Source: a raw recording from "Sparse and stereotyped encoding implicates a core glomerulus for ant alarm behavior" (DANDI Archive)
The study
The authors image odour-evoked calcium responses through the antennal lobe, the brain's first smell centre, of living clonal raider ants (Ooceraea biroi). They ask how alarm pheromones are represented across glomeruli and how alike this is between individuals. Other recordings use other alarm pheromones, general odorants or paraffin oil (negative control).

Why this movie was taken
It is one of many recordings in the unilateral alarm pheromone set, not chosen for what it shows. A female worker, 98-104 days into adulthood, expresses GCaMP6s in olfactory sensory neurons (ObirOrco-QF2, 15xQUAS-GCaMP6s; also ie1-DsRed); their axons brighten as calcium rises. The alarm pheromone 4-methyl-3-heptanone (0.75%) is given from 2.3 to 7.3 s. Right antennal lobe, two-photon; up is lateral, right anterior, though the picture may be rotated or mirrored. Left: fluorescence, dim planes brightened. Right: largest dF/F among planes against the first two volumes, black 0% or less to white +222%; falls are not shown, and movement or depth drift can cause speckle, patches or bright edges. Maximum projection of 8 of 33 planes (35-140 µm deep, 15 µm apart), so depth is lost. Sideways movement was cancelled per plane; bleaching was not corrected. 40 volumes, about 1.2 s apart, 0-47.18 s; 0.385 µm per pixel.

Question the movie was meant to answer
Does fluorescence in the antennal lobe change around the odour pulse, and if so where, when and for how long?

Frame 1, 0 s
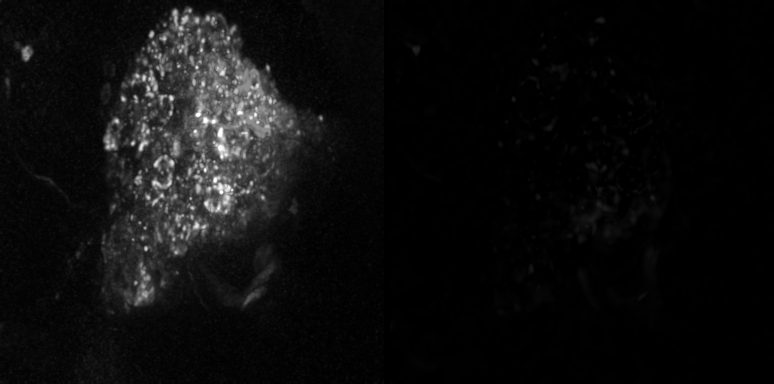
The antennal lobe is at rest before the odour arrives, its sensory axons carrying only their baseline calcium. Olfactory sensory neurons in the antenna send axons into this lobe, where they branch into glomeruli and synapse onto projection neurons and local interneurons. In insects generally, neurons with the same odorant receptor tend to converge on the same glomerulus, so an odour's identity can be read from which glomeruli light up. This ant has about 500 glomeruli, reflecting its expanded receptor family.

GCaMP6s is driven through Orco, the co-receptor these receptors need, so the signal reports sensory input rather than the lobe's output. Resting fluorescence already outlines the packed neuropil: the rings are probably glomeruli whose sensory terminals crowd the rim, and the bright points probably varicosities or axons seen end-on. The smooth curved strands beside the lobe lack such points, so they are probably not sensory terminals; they could be muscle or other tissue.

4-Methyl-3-heptanone should depolarise neurons whose receptors bind it, letting calcium into their terminals. At higher doses it activated only a handful of glomeruli in this species (PMC11265976), so a real response here should be sparse. The dF/F map is almost dark, with only faint flecks and partial rings. This volume belongs to its own baseline, so the darkness sets the reference and does not prove silence; the flecks are probably noise or slight tissue movement.

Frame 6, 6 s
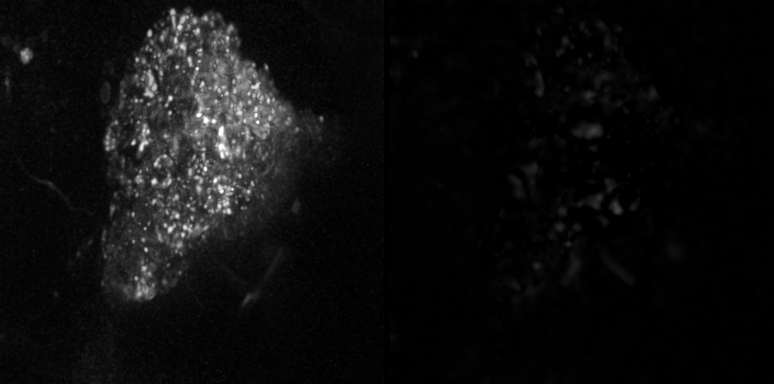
The sensory terminals show no clear, strong calcium response yet, although the pheromone has been flowing for nearly 4 s. From about 2 s, weak dF/F patches spread over much of the lobe; they are strongest at 5 s in the part nearest the curved strand, where the lobe-wide mean is still only about 6%, then fade by 6 s while the odour is still on.

Tissue movement probably explains much of this. Ring-shaped glomeruli lost parts of their outline by 1-2 s, beginning before the odour, as if the lobe had shifted in depth, and the patches are irregular rather than glomerulus-shaped. A weak calcium rise could be hidden among them.

The clearest candidate is a compact, roughly glomerulus-sized patch in the middle of the lobe, new at 6 s. A fainter curved streak near the upper margin, away from the strand, also emerges by 6 s. Sensory neurons sharing one receptor could produce either, but they must persist to count as a response.

The strand bends and changes shape between volumes, so it is mobile tissue, possibly muscle.

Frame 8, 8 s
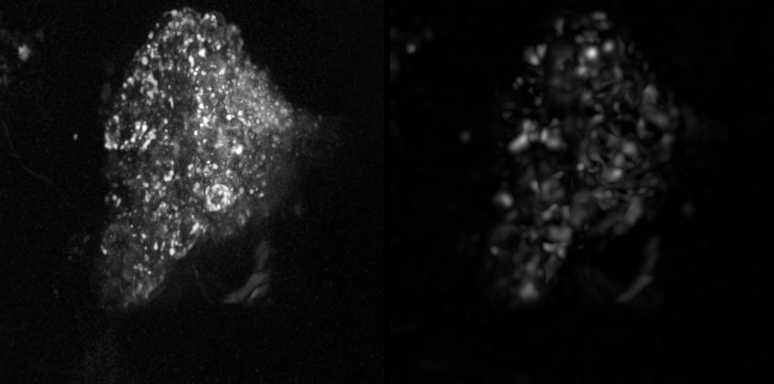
The lobe is now moving, and that probably accounts for much of the sudden spread of dF/F, so a broad sensory response cannot be claimed. Between 6 and 8 s, patches spread across nearly the whole neuropil as the odour ends, and the lobe-wide mean climbs from about 4% to 25%. Meanwhile a ring-shaped glomerulus near the strand sharpens, the thin process outside the lobe shifts and fades, and the strand broadens and gains dF/F itself. Structures outside the lobe changing together point to tissue shifting in depth, perhaps because the ant moved. Whether the pheromone provoked that is a guess.

Some terminals may still be loading calcium. Compact patches at the lobe margin opposite the strand's side, and near the lobe's tip farthest from the strand, appear by 7 s and are brighter in the same places at 8 s, as expected if input from a few receptor types builds up. They rise in step with the rest of the lobe, though, so they must outlast the movement to be convincing.

The central patch I favoured at 6 s does not strengthen: it stays near 20-27% and loses its outline as the surrounding tissue brightens around it, so it no longer stands out as a response.

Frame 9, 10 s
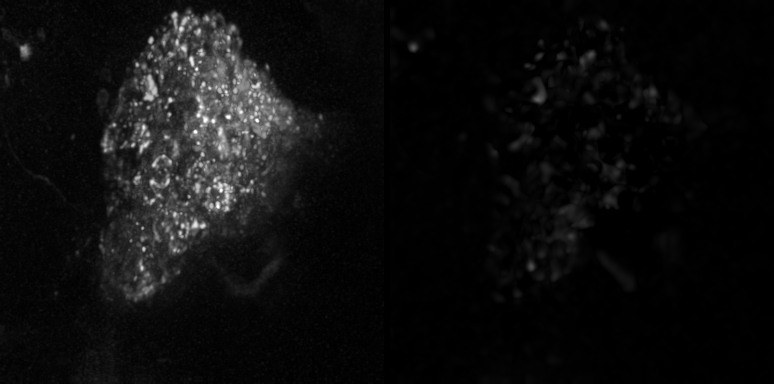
The rise in dF/F collapses across most of the lobe within one volume, about 1.2 s, soon after the odour ends at 7.3 s; the lobe-wide mean falls from about 25% to 6%. Sensory terminals clearing calcium after the pheromone stops could contribute, since GCaMP indicators release calcium at roughly 1-5 per second (PMC5138832). Tissue moving back towards its baseline depth would do the same, and the lobe clearly moved: the sharp ring-shaped glomerulus near the strand breaks into scattered points, another ring re-forms mid-lobe, and the strand bends into a fainter curve.

Of my two candidates, the margin patches leave only a dim remnant in roughly the same place, consistent with decaying input to a few glomeruli but not proof of it. The patch near the far tip is largely gone, with only a small fleck nearby, so it is weakened as a response.

The exception is a curved patch near the upper margin on the candidates' side, faint since 6 s. It strengthens to about 30% while its surroundings dim, over a compact cluster of varicosities that brightens in the fluorescence too. Late calcium in one glomerulus would look like this; a bright structure carried into the imaged depths could as well.

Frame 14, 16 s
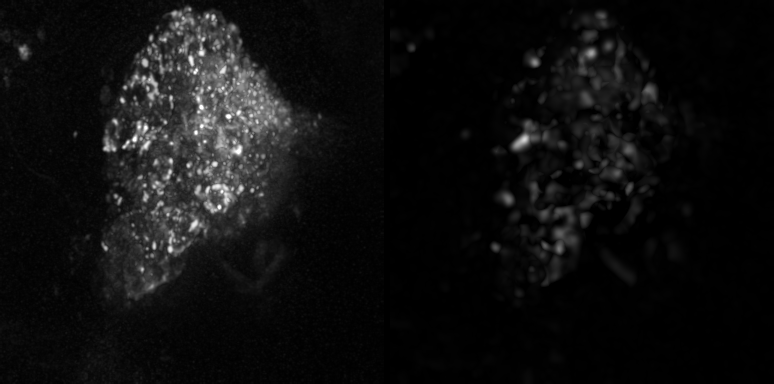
One small site holds its signal after the pheromone, while the rest of the lobe stays quiet until it shifts abruptly at 16 s. From 10 to 15 s the lobe holds fairly still and dF/F averages only 5-8%, yet the upper-margin patch stays at about 23-33%. It persists even at 12 s, when the glomeruli lie closest to their pre-odour arrangement. That makes it the best candidate for a delayed response, plausibly one glomerulus, but it falls to 10% with the shift, so displacement could still explain it.

At 16 s, more than 8 s after the odour ended, patches flare across the lobe just as the mid-lobe ring-shaped glomerulus breaks up and the glomerulus near the strand sharpens again. The spots near the far tip flare too. This resembles the 8 s burst without any odour, so movement can produce such a pattern by itself, which weakens a pheromone reading of that burst.

The margin patch lingers dimly, nearly fades by 15 s, then flares with the shift. Its brightness therefore depends at least partly on tissue position, though a small earlier calcium response there remains possible.

The strand keeps changing shape between volumes, consistent with mobile tissue, possibly muscle.

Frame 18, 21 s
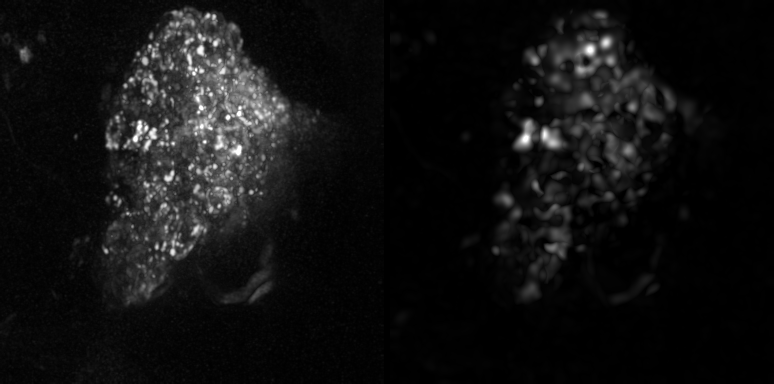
The lobe keeps shifting in depth from one volume to the next, and this probably drives most of the dF/F rise, which by 21 s is the highest so far, more than 13 s after the pheromone stopped. The signal swings rather than builds, strengthening at 18 s, falling at 19 s and surging across the lobe at 21 s. At 18 s the glomeruli take up nearly the arrangement they had at 8 s, and dF/F is almost as high (about 22% against 25%) with no odour. Tissue position alone can therefore reproduce most of the burst at odour offset.

Glomerular outlines change alongside: the mid-lobe ring returns at 17 s and breaks up again at 18 s, while the ring near the strand stays sharp until 18 s and then fragments. The strand switches between a faint V and a thick curve that gains dF/F itself, so muscle contraction, perhaps feeding or pumping movements, is a plausible but unproven cause.

The margin patch stays bright at 17 s while the neighbouring lower lobe darkens, gains a weaker partner on its inner side at 18 s, dims at 19 s, then flares with that partner at 21 s. Spots near the far tip flare too. Spontaneous calcium input remains possible, but without odour these repeats further weaken both sites as pheromone responses.

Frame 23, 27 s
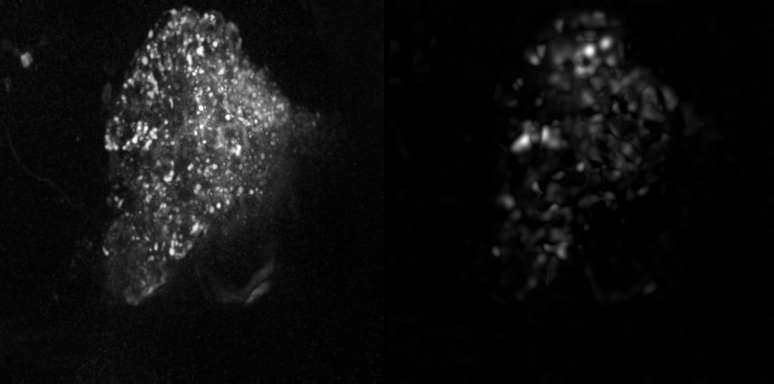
The lobe stays in its displaced state from 21 to 24 s and then partly returns, so the sensory terminals still show no clear pheromone response. dF/F stays high, at about 32-35% on average, then drops by more than a third within one volume at 25 s and holds near 20%, still far above its level at 10-15 s. As it drops, the thin process outside the lobe comes back into view. It had faded during the 8 s burst, so tissue moving part of the way back towards its baseline depth is the likeliest cause. The strand also breaks into separate pieces, fades and re-forms its curve.

Depth does not map simply onto dF/F, though: the ring-shaped glomerulus near the strand is sharp at 25 s, as it was at 8 s, although dF/F is falling now and was rising then.

The paired margin patches and the spots near the far tip outlast the drop, dimming at 25 s and partly recovering by 27 s. Incomplete return of the tissue probably explains this. Late or spontaneous calcium input to a few glomeruli remains possible, but nothing links it to an odour that ended nearly 20 s ago.

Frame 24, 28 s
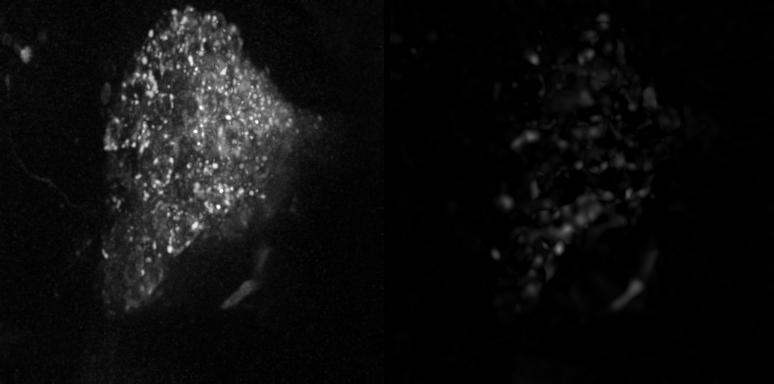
The lobe moves most of the way back towards its early arrangement, and the sensory terminals' late candidate signals fade with it. Within one volume, average dF/F halves from about 20% to 9%. The paired margin patches lose most of their brightness, the inner one nearly all of it, and the cluster near the far tip shrinks to faint spots. GCaMP6s could lose part of a calcium signal in about 1.2 s, but the cluster of bright varicosities under the margin pair also breaks up and rearranges in the fluorescence, so displaced tissue is the simpler explanation. Their recovery at 27 s was therefore brief, which weakens late or spontaneous input there.

The thin process outside the lobe sharpens and the glomerular pattern comes close to those of 7 and 19 s, as expected from a return. The change is not uniform, however: the lobe edge facing the strand gains a weak band of dF/F while the strand turns from a curve into a thick, straight rod and brightens too. Some tilting or deformation probably accompanies the return, perhaps from pull by neighbouring muscle, though that is a guess.

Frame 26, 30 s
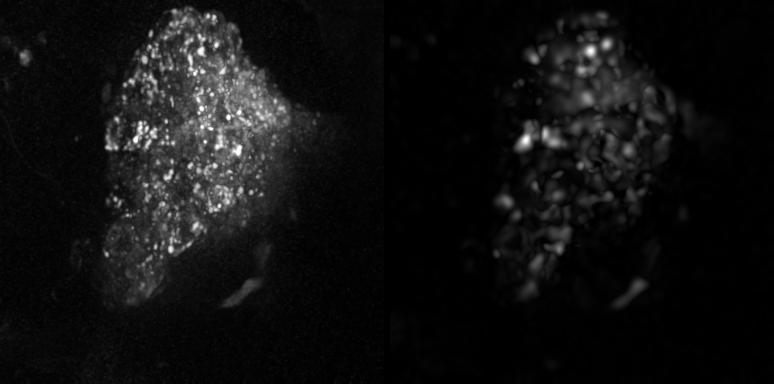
The lobe probably jumps back into its displaced position, producing another broad dF/F burst about 23 s after the pheromone stopped. At 29 s the lobe is still fairly quiet, with only a mid-lobe patch strengthening. By 30 s dF/F has risen across most of the neuropil. The mid-lobe ring-shaped glomerulus breaks up, the one near the strand sharpens and the thin outside process fades, the same combination seen at 8 s. The burst at odour offset therefore looks still less like a pheromone response.

The paired margin patches and the far-tip spots flare most, and varicosities at the margin brighten in the fluorescence too. Their return with this state suggests a dependence on tissue position, although spontaneous calcium input to those glomeruli could add to it.

The strand bends at 29 s and is a straight rod again at 30 s, yet the edge band does not return with it. This weakens my idea that the strand's pull deforms that edge.

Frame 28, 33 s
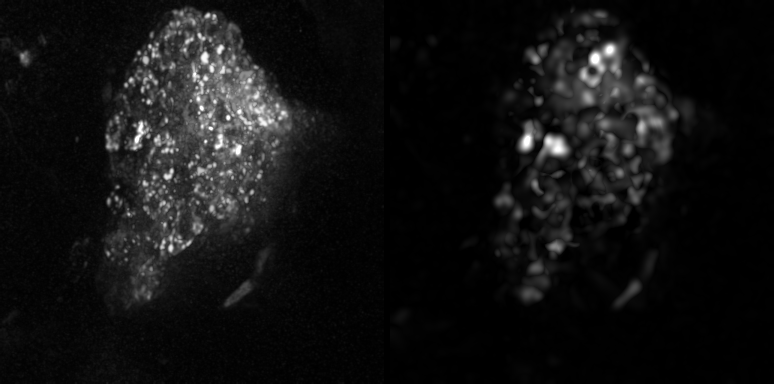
The lobe keeps its displaced position for one more volume, then shifts again by 33 s, so the sensory terminals' dF/F climbs further, to about 36% on average, and is redistributed. At 31 s the glomerular pattern is largely preserved while the strand bends from a rod into a curve; by 33 s both change more. The lobe and the strand may therefore be moved by the same event, although this does not show that one pulls the other. By 33 s the ring-shaped glomerulus near the strand has broken into points and the lobe end nearest the strand has changed its texture.

With this shift the inner margin patch brightens, widens and moves inward, while varicosities there rearrange in the fluorescence; displacement explains this more easily than calcium rising in fixed terminals. The shoulder opposite the margin pair also gains irregular dF/F.

The paired far-tip spots and the small ring beside them brighten almost in place. Spontaneous calcium input is a little more plausible there, but they have flared with earlier shifts too, and the odour ended about 25 s ago.

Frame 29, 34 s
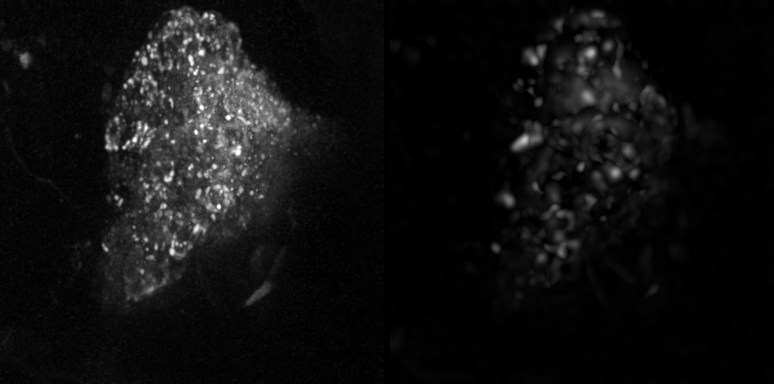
The lobe swings part of the way back, into an arrangement it already held during the earlier bursts at 8 and 18 s, and dF/F falls by about 40% within one volume. Its average of about 22% is close to that of those bursts, so this is a smaller displacement rather than a return to rest. As dF/F falls, the thin process outside the lobe becomes clearer and the ring-shaped glomerulus near the strand re-forms. The strand breaks up and shifts at the same time.

The far-tip spots dim to about a third and the small ring beside them loses its outline, so spontaneous calcium input, which I had rated slightly more plausible there, now looks less so. The inner margin patch almost disappears and the shoulder signal fades. Only the outer margin patch remains clear, reshaped into a slanted bar beside rearranged varicosities; residual displacement probably explains it. GCaMP6s decay could contribute, but not the rearranged structure.

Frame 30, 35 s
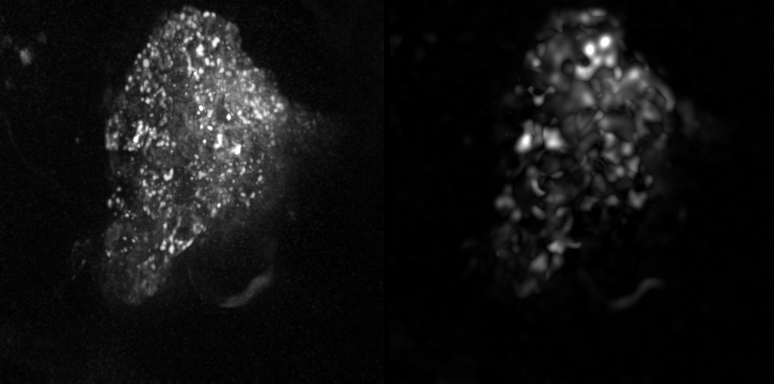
The lobe swings out of the intermediate position it held for one volume and moves farther from its early arrangement than in the first bursts, so its sensory terminals again show a broad dF/F rise, to about 37% on average, about 28 s after the pheromone stopped. As dF/F returns, the ring-shaped glomerulus near the strand breaks up and the thin outside process fades, while the strand broadens into a curve with dF/F of its own. Displacement is again the likeliest cause. The shoulder opposite the margin patches gains a narrow arc along its edge, as a shifted boundary would.

The inner margin patch reappears beside the outer one as varicosities there rearrange, supporting its dependence on tissue position. The two far-tip spots brighten most, almost in place, and part of the small ring beside them returns. Spontaneous calcium input to a few terminals could add to this, but their repeated rise and fall with the lobe's shifts leaves no clear sign of a delayed pheromone response there.

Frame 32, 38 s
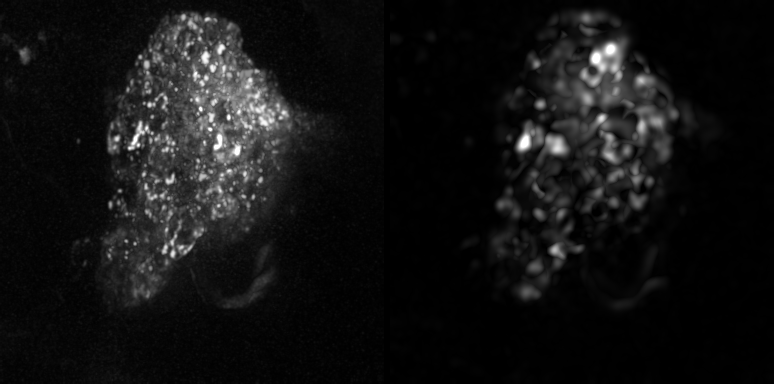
The lobe stays largely in its displaced position, so the sensory terminals' dF/F stays high, reaching the recording's highest lobe-wide mean so far at about 40%, and keeps much the same pattern about 30 s after the pheromone stopped. The paired margin patches and far-tip spots remain the brightest sites and barely change in shape or place. A brief burst of input would probably begin to fade over nearly 3 s, so this plateau fits a held displacement better. Sustained calcium in a few glomeruli would look similar and cannot be excluded.

Smaller changes suggest slow drift rather than another jump. The small ring beside the far-tip spots closes by 36 s and stays, the arc along the shoulder breaks up while patches further along that edge strengthen, and the lobe end nearest the strand gains a spot as its fluorescence grows hazier.

The strand meanwhile widens into a broader curve without dimming. It is about as steady as the lobe here, so the two tend to be quiet together, though this does not show what moves them.

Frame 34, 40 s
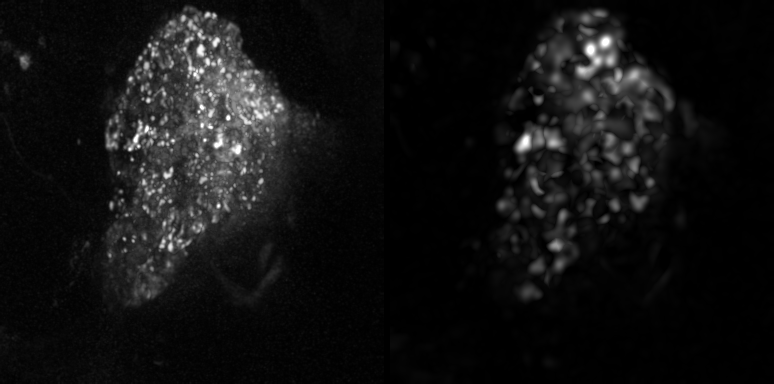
The lobe drifts again at 39 s and shifts more clearly by 40 s, so the sensory terminals' dF/F is rearranged and falls only in parts of the neuropil, nearly 33 s after the pheromone stopped. The ring-shaped glomerulus near the strand, already hazy, breaks into points, mid-lobe patches dim and fragment, and the shoulder regains its smooth edge arc, as a moved boundary would. The thin process outside the lobe partly reappears, but the glomeruli stay as far from their pre-odour arrangement as before and average dF/F only slips from about 40% to 35%. This is probably a tilt or sideways-in-depth shift within the displaced state rather than a return.

The inner margin patch dims over both steps, while the outer one stays bright and the paired far-tip spots dim only moderately. The small ring beside those spots opens into a hook by 39 s. Sustained calcium in these few terminals remains possible, but nothing ties it to the odour.

The strand thins to a faint V and largely loses its dF/F, consistent with mobile tissue leaving the imaged depths.

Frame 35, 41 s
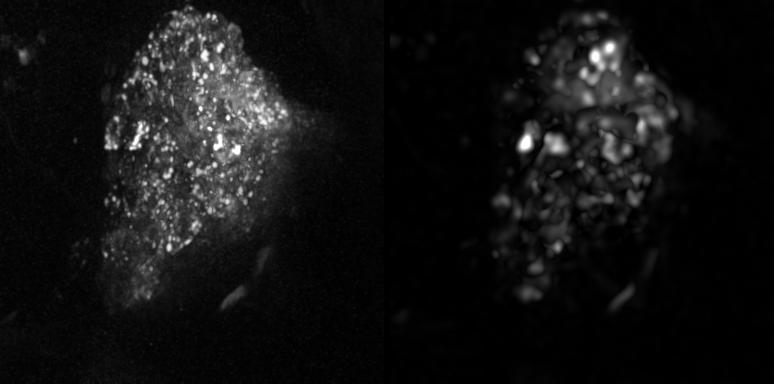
The lobe leaves its 40 s position for one it held at 33 and 36 s, so the sensory terminals' dF/F is rearranged again about 34 s after the pheromone ended. The thin outside process fades once more, and part of the outline of the ring-shaped glomerulus near the strand re-forms. A smooth, diffuse dF/F rise spreads below the far-tip spots while patches in the lobe half nearer the strand mostly weaken, so this looks more like tilt or uneven deformation than a uniform shift.

The small ring beside the far-tip spots closes again from its hook, and the shoulder arc breaks up, reversing the 40 s changes within one volume. The inner margin patch rebrightens and separates from the outer one as varicosities there regroup, again tying it to tissue position. The outer patch and far-tip spots persist through both positions, so sustained calcium in a few terminals remains possible, without any link to the odour.

The strand splits into two short, brighter rods with dF/F of their own, as mobile tissue re-entering the imaged depths would.

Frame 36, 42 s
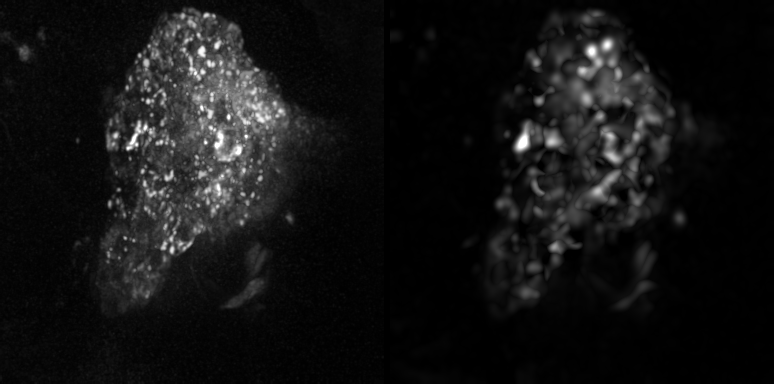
The lobe shifts again within its displaced range, so its sensory terminals' dF/F spreads through the half nearer the strand, about 35 s after the pheromone stopped. The clearest sign that tissue has moved lies outside the neuropil: a compact spot between the shoulder and the strand, faintly visible before the odour, flares in both fluorescence and dF/F as it did more weakly at 36 s. A structure carried through the imaged depths would do this. The strand also broadens from two rods into a forked shape.

Inside the lobe, an oblique bar of dF/F strengthens and a thin crescent appears while varicosities nearby regroup. Neither is the compact, glomerulus-shaped rise expected from shared receptor input, so displaced edges are the likelier source.

The small ring beside the far-tip spots opens into a hook again, repeating its 39 s change, and the inner margin patch dims by about a third. The outer patch and far-tip spots persist, the latter weaker; sustained calcium there remains possible, but still without any link to the odour.

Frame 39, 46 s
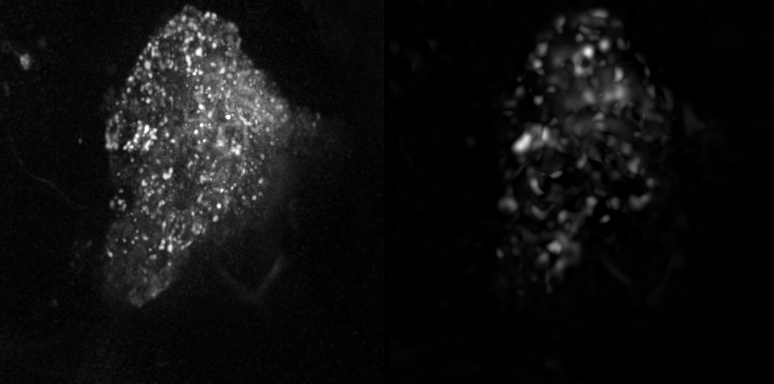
The lobe moves again without recovering its pre-odour arrangement, yet its sensory terminals' dF/F falls across much of the neuropil nearly 39 s after the pheromone stopped. The oblique bar and the spot between the shoulder and the strand weaken at 44 s and strengthen a little at 45 s, as structures crossing the imaged depths would. The larger drop comes at 46 s, when the lobe-wide mean falls from about 37% to 23%: the thin outside process sharpens and the ring-shaped glomerulus near the strand, already broken into points, fades. The strand thickens, then thins to a faint V.

The outer margin patch again becomes a slanted bar as the inner one fragments, much as at 34 s, although the glomeruli are now arranged more as they were at 40 s. The far-tip spots fall to less than half and the ring beside them closes. Because the overall arrangement changed less than dF/F did, a real calcium decline in a few terminals is a little harder to exclude here; local displacement remains the likelier cause, and rearranged varicosities support it.

The crescent and a diffuse rise below the far-tip spots persist. Sustained calcium there remains possible, but the movement prevents a confident pheromone reading.

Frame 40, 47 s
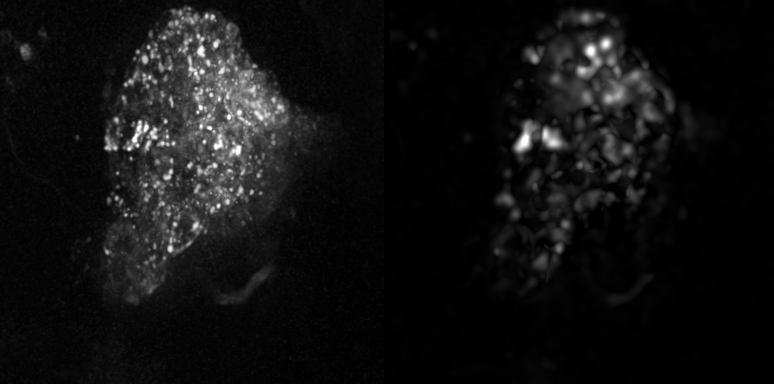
The lobe swings back into the displaced arrangement it held around 24 and 30 s, so its sensory terminals end the recording with another dF/F rise, almost 40 s after the pheromone stopped. The thin outside process fades and the strand thickens from a faint V into a curve with its own dF/F, as in earlier bursts, although the ring-shaped glomerulus near the strand stays broken into points this time.

The margin pair re-forms from the slanted bar and fragments as varicosities there regroup, and the two far-tip spots brighten while the ring beside them opens into a hook. A smooth arc returns along the shoulder, as a moved boundary would. Repeated input to a few glomeruli could add to this, but these sites again follow tissue position.

Overall, no dF/F change can be confidently tied to the odour pulse. That does not show that the sensory neurons ignored 4-methyl-3-heptanone. The best candidate is the compact upper-margin patch, which emerged at about 6 s and held from 10 to 15 s while the rest of the lobe was quiet; a weak or brief response elsewhere could be hidden by the movement.

